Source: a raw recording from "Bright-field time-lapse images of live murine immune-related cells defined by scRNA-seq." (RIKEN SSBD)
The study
The depositors filmed single live mouse cells in bright field, then isolated them with an automated cell picker and profiled them by single-cell RNA sequencing, which gave each cell its type. One set covers three cell lines (T cell, leukemia, hematopoietic progenitor); the other covers primary blood CD4+ T, CD8+ T and B cells.

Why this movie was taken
It is one of many recordings in a collection pairing label-free movies with sequencing-defined cell types; it was not chosen for any event. This cell was typed as the leukemia line; the three lines were imaged as a mixture (inferred from the file name). Nikon Ti2-E, 20x objective, one focal plane; grey levels are optical contrast and depend on focus, with no reporter. 30 frames, 1 min apart, 0 to 29 min. The field is a 32 x 32 µm crop, enlarged 4x to 400 x 400 px (0.08 µm per pixel), so fine detail is limited. The crop appears to be re-centred on the cell (inferred), so travel cannot be read from position. No treatment or control is recorded; medium, temperature and substrate are unknown.

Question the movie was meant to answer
What do the outline, internal texture and surface of this cell look like, and do they change over 29 minutes?

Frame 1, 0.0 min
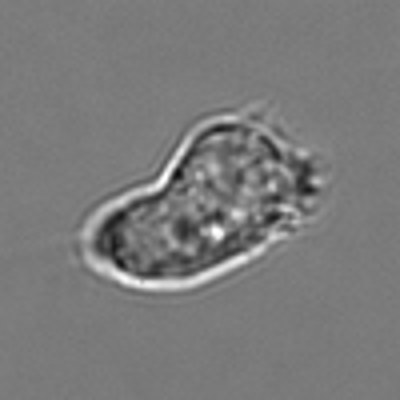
This is a single living mouse leukemia-line cell, typed by sequencing after filming. Its shape is set by a contractile actin-myosin cortex beneath the plasma membrane, while local actin assembly pushes out ruffles and protrusions. In other leukocytes, a cell at rest in suspension is nearly round, and polarising gives it a protrusive front and a contractile rear, the uropod. The recording asks whether this cell's outline, interior and surface hold steady or are remodelled over half an hour, without label or known stimulus.

The cell is already polarised: it is about 20 µm long and has an indentation along one flank, dividing it into two broad lobes. One end is smooth and rounded, as expected where membrane lies taut over the cortex. The opposite end carries an irregular fringe with fine projections, probably ruffles or short filopodia, though retraction fibres or a uropod would look similar. One frame therefore cannot say which end leads. The indentation probably reflects bending or local cortical contraction; with only one flank clearly indented, it is weak evidence for division.

The cytoplasm is densely granular, with a very refractile body beside a darker round spot, perhaps a lipid droplet, granule or vacuole. No nuclear boundary can be identified. The continuous, sharp cell edge suggests an intact cell, without obvious apoptotic blebbing.

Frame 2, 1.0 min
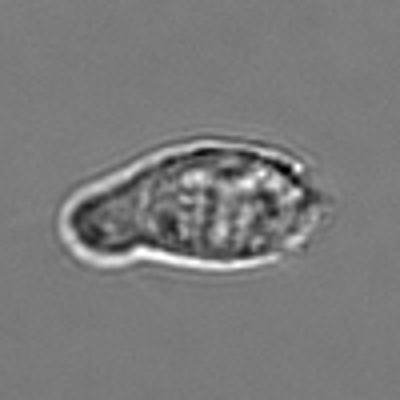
The cell reshapes its whole body within a minute, showing an actively remodelled cortex. The indented flank fills out to a smooth slope, while a new notch forms on the opposite flank, closer to the smooth end. That end is now a narrower, blunt lobe joined to the wider body at a shallow neck. The cortex has probably relaxed at the old indentation and contracted at the neck, although a loosely attached cell rolling about its long axis could also shift the notch between flanks. This shift further weakens the case for a division furrow.

The lobe's cytoplasm is less granular, with most coarse granules in the wider body. In other migrating leukocytes, actin-rich protrusions often exclude organelles, but a smooth, narrow lobe also suits a uropod. Against the fixed background the cell lies about 10 µm farther toward its ragged end than a minute ago, so the lobe more likely trails, unless the whole field shifted. The ragged fringe, now smaller, would then be ruffles at a front. The brightest refractile body cannot be traced confidently, perhaps because it moved out of focus.

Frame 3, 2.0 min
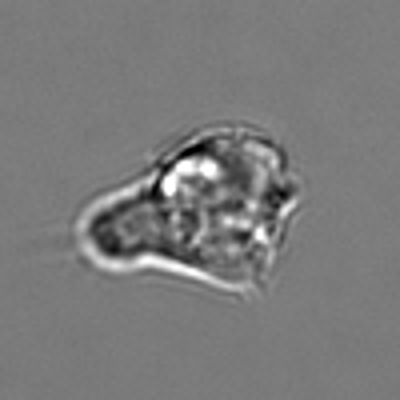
The cell shortens and spreads at one end, turning from a spindle into a wedge: its length falls from about 21 to 18 µm while the granular body widens by roughly 3 µm. The broad end now fans into an angular, uneven margin with weaker edge contrast than the lobe, as expected if actin assembly is pushing out a thin, flattened sheet. The opposite lobe keeps its smooth, rounded outline, fine-textured cytoplasm and neck, so it is a persistent structure.

Very faint streaks trailing from the lobe's tip could be retraction fibres, and a narrow, contracted lobe behind a spreading front would fit a uropod. The cell has also moved a further 8 µm or so toward its broad end, measured against the fixed background, which suits this polarity if the field itself held still.

Several strongly refractile patches now lie beneath one shoulder. They may be vesicles or droplets brought together as the cytoplasm is displaced, but local thickening or a focus change could also brighten them.

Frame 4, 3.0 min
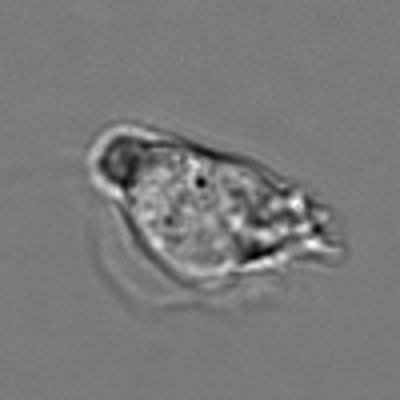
The cell has probably pushed a thin lamella out from one flank: a faint, granule-free sheet now reaches about 3-4 µm beyond the body, with a curved, slightly scalloped outer edge. Branched-actin assembly can build such a sheet within a minute. Defocus fringes are less likely, because the sheet borders only this side.

The previously spread end has meanwhile narrowed into a ragged, refractile tail, lengthening the cell to about 22 µm. This looks like cortical contraction or retraction from attachment points, so my reading of that end as the front no longer holds; protrusion has shifted to the flank. The smooth lobe has shortened to a small cap marked off by a dark boundary, perhaps as its cytoplasm drained into the body. The cell also lies about 20 µm back from its 2 min position, twice either earlier step and against them, so a shift of the whole field is likely and the earlier run is uncertain.

The body's granules are more evenly spread and the bright shoulder cluster is gone, consistent with flattening or a focus change. Two dark round spots now stand out, probably vesicles or droplets.

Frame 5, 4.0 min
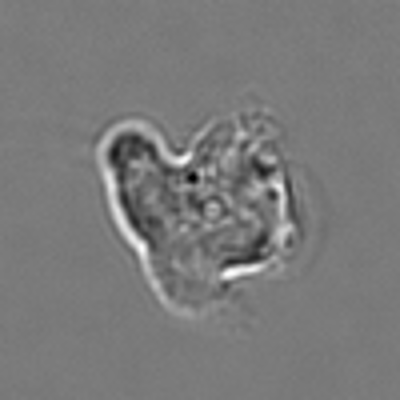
The cell breaks its single long axis and spreads in several directions at once, going from a tailed wedge about 22 µm long to a three-cornered body roughly 16 by 18 µm. The ragged tail has been drawn in, probably by actomyosin contraction after attachments released. Two broad, weakly contrasted extensions now leave opposite flanks, one ending in irregular ruffles and the other in a faint fringe, as expected of thin actin-driven protrusions. The smooth lobe has refilled and bends away from the ruffled extension across a deep notch. That notch may be local contraction, or simply the gap between two advancing regions.

Measured against the fixed background, the cell has moved about 6 µm toward the flank that carried the lamella at 3 min, and granular cytoplasm now fills the ground the sheet covered. This supports a real protrusion that the body followed, although a similar faint arc on the opposite side could be another thin sheet or a defocus fringe. The lobe lies beside this direction of travel rather than directly behind it.

One dark spot keeps nearly its position within the cell, probably the same vesicle or droplet. A ring-like body nearby, nearly 2 µm across, may be a vacuole newly in focus.

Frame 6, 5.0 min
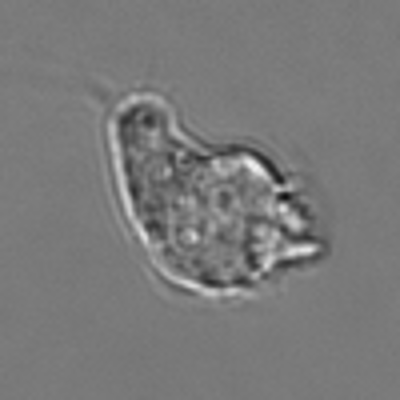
The cell gathers itself back onto one axis, becoming a pear-shaped body about 19 µm long. It withdraws the ruffled side extension, but it has also moved 5-6 µm toward the opposite, faint-fringed one, so that protrusion was probably overtaken by the body rather than pulled in. The former margins are now smooth, sharply refractile edges, and the deep notch beside the lobe has opened into a shallow curve. Cortical actomyosin contraction combined with actin disassembly could remove a thin, poorly anchored sheet this quickly. The notch was therefore probably the gap between protruding regions rather than a constriction.

Refractile folds and a tapered spike about 5 µm long now crowd the end opposite the lobe, perhaps membrane and actin bunched up as the sheet collapsed. This end has alternated between spreading and raggedness, so I would now call it a repeatedly ruffling region rather than settle on a tail.

Faint streaks again leave the lobe's tip and could be retraction fibres, though thin protrusions remain possible. The cell is travelling largely across the lobe's axis, so the streaks alone do not make the lobe a rear. A bright body with a faint ring may be the earlier vacuole displaced, but its identity is uncertain.

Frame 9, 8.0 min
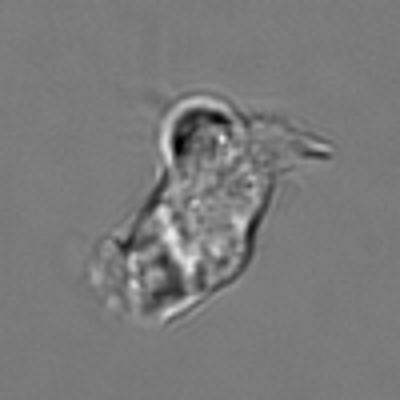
The cell splits its protrusive activity between two opposing regions, then favours one. By 6 min it has drawn in most of the folds at its ragged end. By 7 min it extends two arms, one with a rounded tip and the other with fingers and a faint sheet, with a smooth concave edge between them. That arc suggests contractile cortex under tension between protruding or attached corners. By 8 min the rounded-tip arm is gone; the thin, spiked wedge now beside the lobe may be its remnant or a new protrusion. The body lengthens toward the fingered arm, now a ragged, granular sheet. In neutrophil-like leukocytes, pseudopods become more numerous as a cell changes direction [PMC5614560], which would suit this stage.

Against the fixed background the cell shifts about 12 µm between 5 and 8 min, toward the fingered side. The lobe, still trailing faint streaks, lies to the side of this path, so these minutes do not strengthen the uropod interpretation. It has become rounder and darker-edged, probably thicker, though focus may contribute. A refractile ridge behind the ragged sheet may be folded membrane. My idea of a single ruffling end was too narrow: protrusion moves around the body.

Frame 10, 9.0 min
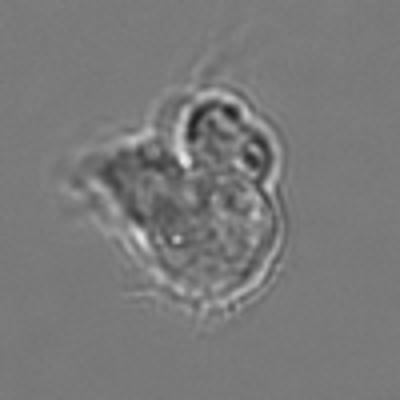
The cell advances about 11 µm in one minute, toward the side on which the fingered arm had formed, so that arm probably did become the working front. The body now lies over the ground the ragged sheet occupied at 8 min, which means the sheet was overtaken or absorbed rather than simply given up. A new wedge, dark and ragged at its tip, points toward this leading side and is probably fresh actin-driven protrusion. The rest of the advancing margin is broad and rounded, with short, fine spikes that may be filopodia or small retraction fibres.

The lobe now lies behind, and longer faint streaks leave its tip back along the path just taken, as expected of retraction fibres. This is the clearest support so far for a trailing, uropod-like lobe. The spiked wedge beside the lobe has been replaced by a smooth bulge, perhaps cytoplasm pushed into the collapsed protrusion by cortical contraction. It holds a dark spot with bright rims, probably a vacuole or droplet, so it is not an organelle-free bleb. The refractile ridge is gone, as expected of a transient fold.

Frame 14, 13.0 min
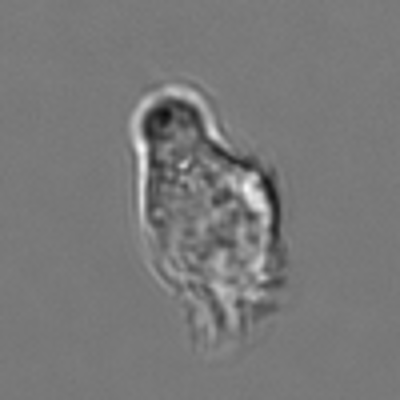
The cell travels about 20 µm in three minutes, first toward the side arm and then obliquely away from the lobe, before nearly halting at 13 min. The wedge beside the lobe first broadens into an arm with a faint sheet at its tip by 10 min, supporting active protrusion there, then narrows to a dark knob on a short stalk by 11 min and is gone by 12 min. Because the body moves over the ground where the knob stood, the arm was probably absorbed as the cell caught up with it, with cortical contraction perhaps narrowing it too. A bulge left near its base at 12 min flattens by 13 min, perhaps as its contents join the body.

Meanwhile the end opposite the lobe turns ragged, then sends out finger-like folds, about 5 µm long at 13 min. They are probably actin-rich ruffles, since they appear as the cell lengthens to about 21 µm on its single axis. The lobe's trailing streaks shorten and vanish, as expected if rear attachments release, though focus could hide them. A refractile band along one flank persists from 12 min, probably a thickened or folded margin.

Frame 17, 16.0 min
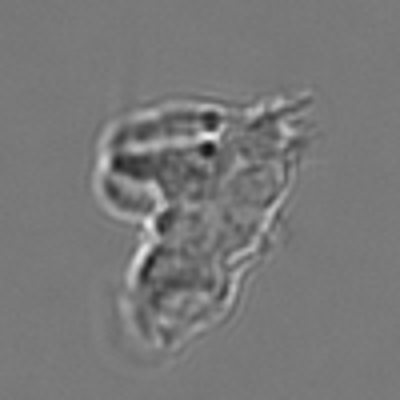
The cell makes a sustained run of about 22 µm in three minutes, away from the lobe, while its protrusive activity is again divided between two regions. By 14 min the fingers opposite the lobe have given way to a blunt, refractile edge, while a ruffled arm extends beside the lobe. That arm becomes a broader, straight-edged region by 15 min, then a spiky fringe by 16 min, as expected of actin-driven protrusion followed by partial retraction. The opposite end, on the leading side, tapers to a spike, then rounds off with a faint arc, either a thin sheet or a defocus fringe.

The lobe, the cell's steadiest part, is now remodelled too: it rounds up and darkens by 15 min, then lengthens and develops lengthwise ridges by 16 min. Cortical contraction probably crumples its excess membrane into pleats, perhaps as the rear is pulled forward. Two dark spots at one ridge's end could be vesicles or merely fold ends. The two-sided waist at 14 min does not persist as a furrow, arguing against division.

Faint streaks reappear at the lobe, pointing back along the path, so their loss by 13 min need not have meant lasting release.

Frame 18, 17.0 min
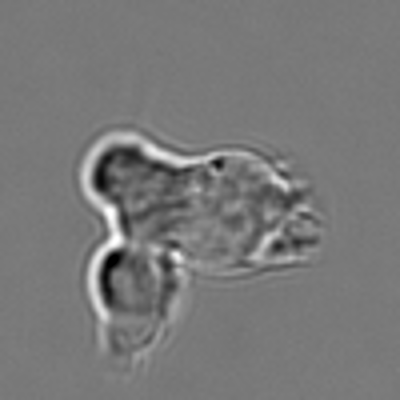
The cell swells its tapered end into a second thick lobe while moving about 8 µm in that general direction; most of its bulk now lies toward the fringed region, giving it three corners. The end that carried a faint arc at 16 min is now dark-edged and joined to the body by a neck about 5 µm wide, where internal streaks converge. Measured against the fixed background, this end has reached about 6 µm farther forward, so cytoplasm has probably been driven into it through the neck rather than withdrawn. Local cortical contraction could hold the neck narrow. The faint fibres at the new lobe's tip may be fine protrusions or attachments.

The pleated lobe becomes smooth and rounded within the same minute, as expected if cytoplasm refills it and pulls its membrane taut. The lobes have probably kept their places, but a swing of the body could have swapped them. Opposite both, the spiky fringe becomes folded and fan-like, consistent with continued ruffling. One dark, bright-rimmed spot remains after the ridges vanish, favouring a vesicle or droplet over a fold end. The neck's unequal compartments still give little support for division.

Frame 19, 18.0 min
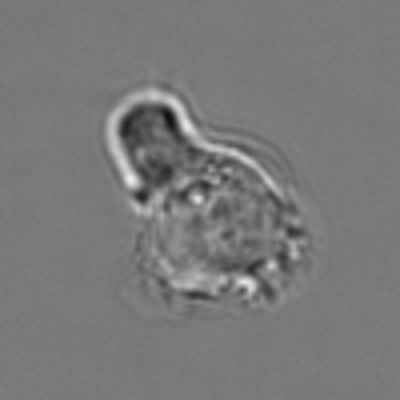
The cell loses its second lobe within a minute and returns to one axis: a smooth lobe about 6 µm wide on a broad, rounded body, with uneven fringe along much of the opposite margin. The necked compartment has probably merged with the body as its constriction relaxed, or flattened into the faint, low-contrast margin now at its former place. A small dark knob at the remaining lobe's base may be left from the cleft between the two lobes. The neck's disappearance further argues against division.

The fan has given way to a beaded, refractile fringe that extends around the body, as expected if ruffling spreads along the margin while the folded sheet is partly drawn in. One smooth lobe opposite a wide ruffled edge again resembles a uropod and front, and the cell moves 3-4 µm away from the lobe in this minute, which agrees with that polarity.

Granules now gather at the lobe's base beside a bright, dark-rimmed body, probably a vesicle or droplet. It could be the earlier dark spot at a different focus, but I cannot trace it.

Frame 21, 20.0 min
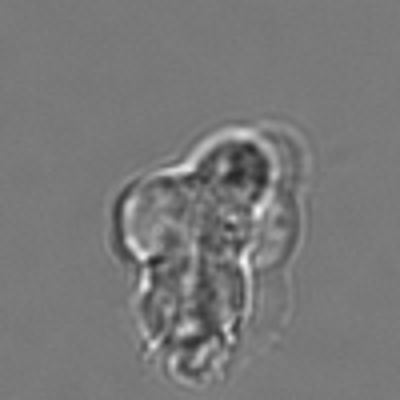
The cell turns and moves about 9 µm in each of these two minutes, first sideways and then nearly at right angles, so the wide front I suggested at 18 min does not last. At 19 min a thin, angular sheet with fine spikes at its corners lies on the side the cell has just left, over ground the body covered at 18 min. It is therefore at least partly a thinned, trailing margin with retraction fibres rather than a fresh front. A thick, blunt arm forms elsewhere. By 20 min the sheet is gone and a smooth, rounded bulge stands on that flank, while a long arm ending in crumpled ruffles points along the new direction of travel and stretches the cell to about 21 µm. Lengthwise ridges in it suggest folded membrane.

A smooth lobe is present throughout, but between 18 and 19 min its direction turns by about 90 degrees and its position shifts about 19 µm, twice the body's shift. It may have swung round, or one lobe may have replaced another. A bright, dark-rimmed body and neighbouring granules stay near its base at 19 min and probably at 20 min, which favours one lobe turning with its organelles.

Beside lobe and arm, a faint, rounded margin now appears. Its internal texture favours a thin lamella or out-of-focus bleb over a fringe alone.

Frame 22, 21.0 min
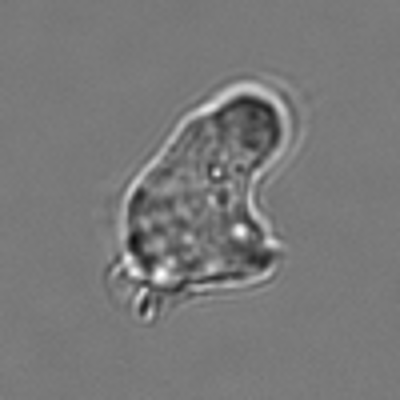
The cell advances about 10 µm within a minute in the direction its ruffled arm pointed, becoming a wedge about 18 µm long with the smooth lobe at its trailing, narrow end. The body now covers the ground where the arm stood, so the arm was a working front that filled with cytoplasm rather than one that was withdrawn. A nearly straight, refractile edge about 11 µm wide now forms the leading side between two corners, probably cortex drawn taut after the advance. One corner carries a small dark knob and a faint loop, probably ruffles; the other ends in a short point, perhaps a small protrusion or attachment.

The adjacent rounded bulge merges into a smooth flank and the arm's ridges vanish, consistent with folded membrane being pulled taut as the arm filled. The faint textured margin also goes, leaving a concave edge, so it was probably a thin protrusion that retracted, though focus may contribute.

The bright, dark-rimmed body and dark spots still sit near the lobe's base, supporting a vesicle or droplet cluster that stays with this region. Other bright bodies near the wide edge are newly distinct and cannot be traced.

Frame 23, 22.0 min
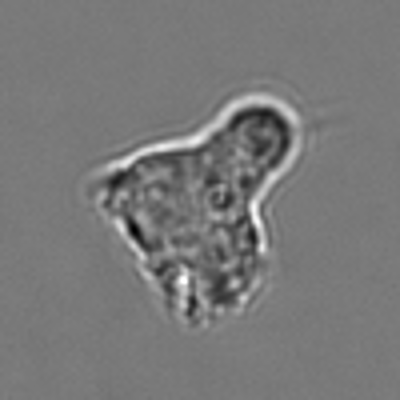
The cell opens its protrusive edge again on two fronts. The nearly straight edge of 21 min gives way to a ragged, granular end with a broken, low-contrast margin, while a pointed corner grows from a previously smooth flank. Both fit local actin assembly pushing out membrane. The short, straight, dark-lined edge between them is probably cortex pulled taut. A bright ridge beside a dark streak at the ragged end may be the earlier knob folded into the advancing margin, though a fresh ruffle would look similar.

The lobe becomes rounder and more distinctly necked, about 5 µm wide, as expected if cortical contraction tightens around its base. Faint streaks reappear at its tip, again compatible with rear attachment.

A ring about 2 µm across and two dark spots sit near the lobe's base, supporting a vesicle or droplet cluster retained there. The ring may be the former bright body at another focus, or its dark neighbour. The bright bodies near the old edge are no longer distinct.

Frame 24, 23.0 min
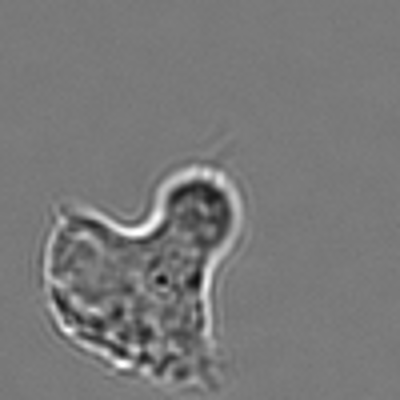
The cell joins its two protruding fronts into one broad, curved margin, with the lobe hanging behind like a handle. The short, straight edge at 22 min, which I read as taut cortex, now bulges outward between a pointed corner and a frayed one, as expected if actin assembly spread into that gap. The flank between lobe and pointed corner has bent into a deep, smooth curve, probably contractile cortex spanning the two. A refractile fold near the frayed end is gone, perhaps taken up as the margin spread.

Small bright beads appear on the lobe's rim near where faint streaks leave, possibly the bases of retraction fibres. Measured against the fixed background, the whole cell moves about 4 µm toward the broad margin, roughly half of its shift within the picture, because the crop moved the other way. The lobe lies directly behind this movement, as a uropod does.

A compact dark spot with a faint bright rim now replaces the ring near the lobe's base, probably the same vesicle or droplet at another focus.

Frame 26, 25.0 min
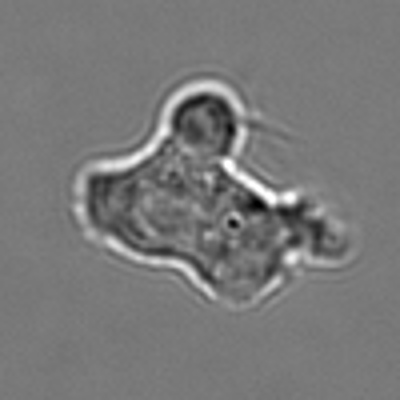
The cell completes a broad fan and then advances about 9 µm past it, so the front gives way as the body moves through it. At 24 min the margin opposite the lobe spans nearly 19 µm, with refractile folds probably marking ruffles. By 25 min the body lies over that former margin, and the cell has instead a smooth blunt arm, a faint-edged rounded corner on the leading side and a dark, ragged arm about 6 µm long, pinched at its base. Uneven actin assembly and cortical contraction could divide the old front this way. Curved ridges in the blunt arm may be folded membrane, and the straight, refractile edge between lobe and ragged arm is probably taut cortex.

The lobe stays rounded and necked, and remains on the rear side of the movement. Its streaks multiply at 24 min, then leave sideways at 25 min, not back along the path, as if the lobe swung past anchored fibres; newly formed fibres could look similar. The cell's return to the middle of the picture is the view catching up with it, not a backward step.

A dark, bright-rimmed spot reappears farther from the lobe; if it is the same vesicle or droplet, it is not firmly held at the lobe's base.

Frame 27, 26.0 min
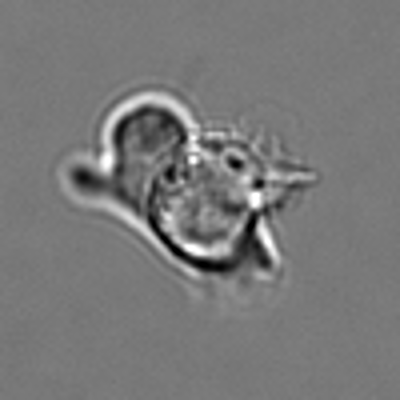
The cell pulls in its wide arms and packs its granular cytoplasm into a compact, rounded body about 9-10 µm across. The blunt arm shrinks to a small dark knob, much as the side arm did at 11 min, consistent with actin disassembly and cortical contraction. A sharp, dark-and-bright curved border now runs around the granules and separates them from the smoother lobe. The body has probably thickened there, or folded over thinner cytoplasm; a nuclear edge is less likely, given the granules inside.

The lobe is broader and less tightly necked, as if cytoplasm refilled it, although part of the old arm may have merged with it. The formerly taut edge beside it now carries fine spikes, with a 4 µm point where the ragged arm stood, probably retraction fibres or collapsed ruffles. A dark wedge at another corner may be folded membrane.

Two separate dark, bright-rimmed spots, one near the lobe's base and one by the spiky margin, suggest that my earlier single-vesicle tracking may have switched between bodies.

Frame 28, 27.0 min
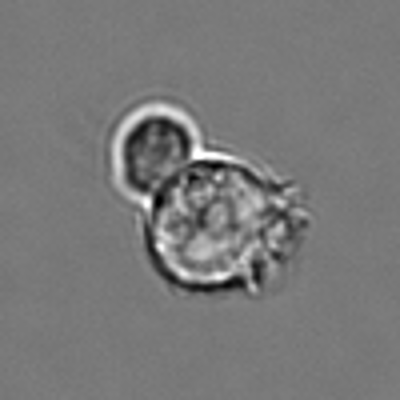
The cell finishes rounding up, drawing its remaining thin cytoplasm into a nearly circular body about 9-10 µm across, with the lobe as a rounded knob beside it. It still moves about 5 µm in this minute, directly away from the lobe, so compaction does not stop it. The small knob and 4 µm point are gone, and the remaining projections form a ragged rosette opposite the lobe. Because it lies on the leading side, the rosette may be an active front of folded actin sheets, like the rosettes of neutrophil-like cells [PMC5614560], as much as ruffles crumpled by contraction. The curved border seen around the granules at 26 min now largely coincides with the cell's outline, supporting my reading of it as a thickening body beside thinner cytoplasm.

The lobe narrows and regains a distinct neck about 5 µm wide, probably as cortical tension rounds both compartments. A dark arc crosses the neck; it could be a contracted ring or one compartment's edge lying over the other, so cytoplasmic continuity is unproven. Unequal compartments still give little support for division.

The body shows several rounded profiles, perhaps vacuoles or nuclear lobes. A dark spot remains near the lobe's base, while its counterpart near the spiky margin cannot be identified.

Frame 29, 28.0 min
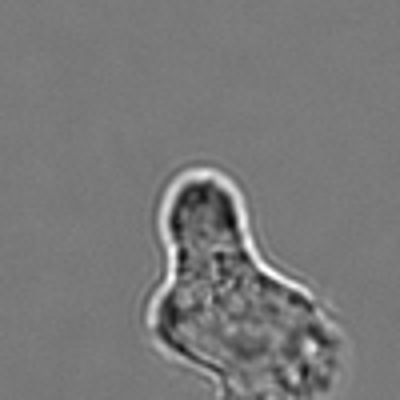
The cell reverses its rounding within a minute and spreads again, so the compact state at 27 min was a pause rather than an endpoint. The sphere flattens into a broad, lower-contrast body extending away from the lobe, as expected if cortical tension falls while actin assembly resumes where the ragged rosette stood. That end is now a granular, frayed region with refractile folds, and because it leaves the crop, its full extent is unknown.

The lobe elongates and opens into the body through a neck about 6 µm wide. The dark arc has gone and granular texture runs through the neck, so the compartments are probably continuous, and division loses further support. Dark spots persist near the lobe's base, compatible with the earlier vesicles or droplets, but the body's rounded profiles are no longer distinct.

Against the fixed background the lobe moves only about 2 µm, far less than its shift within the picture, while the opposite end spreads. The cell is therefore mainly extending from a nearly stationary rear rather than moving as a whole.

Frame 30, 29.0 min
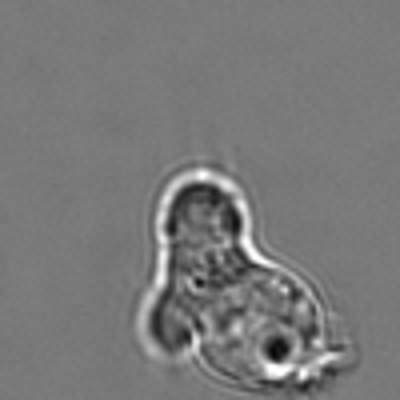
The cell brings up its rear and moves on: the lobe, which had barely moved while the body spread, now advances about 7 µm in the direction of that spreading. The frayed end comes back into view because the crop has moved with the cell, so its return is not evidence of general retraction. It has nevertheless changed form, rounding into a bulging margin with a thin, weakly refractile edge. Folds gather into a bright crest at one corner, probably ruffles compressed as actin sheets folded. A cleft also cuts into the flank, setting off a smooth side lobe about 3 µm wide, through uneven cortical contraction or bulging of the neighbouring margin.

A dark round body about 2 µm across, with a pale halo, appears beside the crest. Folding ruffles can trap fluid in macropinosomes [PMC8355319], so it may be a new one, but a pre-existing vacuole coming into focus or a deep surface pit is equally possible. A smaller dark spot persists near the main lobe's base.

The main lobe keeps its open neck, with a faint streak again at its tip on the trailing side. Over 29 minutes the cell repeatedly remodels its outline and ruffles around this recurring lobe without dividing. The lobe mostly travels at the rear, as a uropod does, though its molecular identity remains unproven.

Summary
This leukemia-line cell crawls while it changes shape. It probably takes its form from a balance between actin assembly, which pushes out sheets and ruffles, and actomyosin contraction, which draws them back. Neither molecule is labelled, so this is inferred from shape and speed. The cell is already polarised at 0 min, with a smooth end opposite a ragged one. Although the view follows the cell, its fixed background pattern shows that from 3 to 29 min the cell covers roughly 170 µm of path, about 120 µm net, at 2-11 µm per minute. Many protrusions that seem to vanish were overtaken by the advancing body: the sheet of 8 min, the knob of 11 min, the ruffled arm of 20 min and the fan of 24 min. Others retract, as the ruffled extension does at 5 min and the blunt arm at 26 min. A second necked lobe appears at 17 min and is gone by 18 min. The cell rounds up at 26-27 min, spreads at 28 min while its rear barely moves, then brings the rear forward at 29 min. A smooth lobe recurs almost throughout, often with faint streaks at its tip. It lies in the rear half of the cell, relative to travel, after 23 of the 26 one-minute steps from 3 min, as a uropod would. The necks and waists never persist, and the cell does not divide or show obvious apoptotic blebbing.

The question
The movie answers this largely. The outline changes almost every minute, between spindle, pear, fan, three-cornered and rounded forms (0, 5, 17, 23 and 27 min). The surface combines a smooth, sharply bounded lobe with ruffles, spikes and thin sheets whose positions shift; 5, 17 and 23 min show this best. The interior is granular, with small dark or bright bodies that cluster, shift or disappear, and a large dark body at 29 min. Outline change is clear. Texture change is less certain, because one focal plane cannot separate organelle movement from focus or thickness. Travel is clear from 3 min on; before that, a 20 µm jump back at 2-3 min probably includes a shift of the whole field. Three other leukemia-line cells in the collection also show a smooth end or knob opposite a ruffled margin for much of their recordings, so the polarised shape is not peculiar to this cell, though four cells do not define the line.

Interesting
1. The lobe recurs and mostly trails while protrusions change around it (9, 15, 21-25, 29 min). Confidence is fairly high for a trailing rear, moderate for one persistent structure, since at 18-19 min the lobe turns by about 90 degrees and shifts 19 µm, and low for a molecular uropod. From 3 to 8 min the cell travels largely across the lobe's axis, so polarity is not fixed. Labelled myosin and ERM proteins, plus interference reflection imaging of adhesion at shorter intervals, would test this.

2. Broad fronts rarely last more than a few minutes in one form (4-5, 8-9, 23-25 min), yet the cell keeps moving. The fronts may be absorbed as the body flows into them, with extra ones helping the cell turn, as pseudopods do in neutrophil-like cells (PMC5614560). The turnover is clear; what steers the cell is unknown. Imaging labelled actin every few seconds on adhesive and non-adhesive substrates, with and without a chemoattractant gradient, would separate absorption from retraction.

3. A dark, haloed body about 2 µm across appears beside folded ruffles at 29 min. It could be a macropinosome, but confidence is low: an older vacuole or surface pit could look the same. Fluorescent dextran uptake, focal stacks and longer filming would distinguish them.

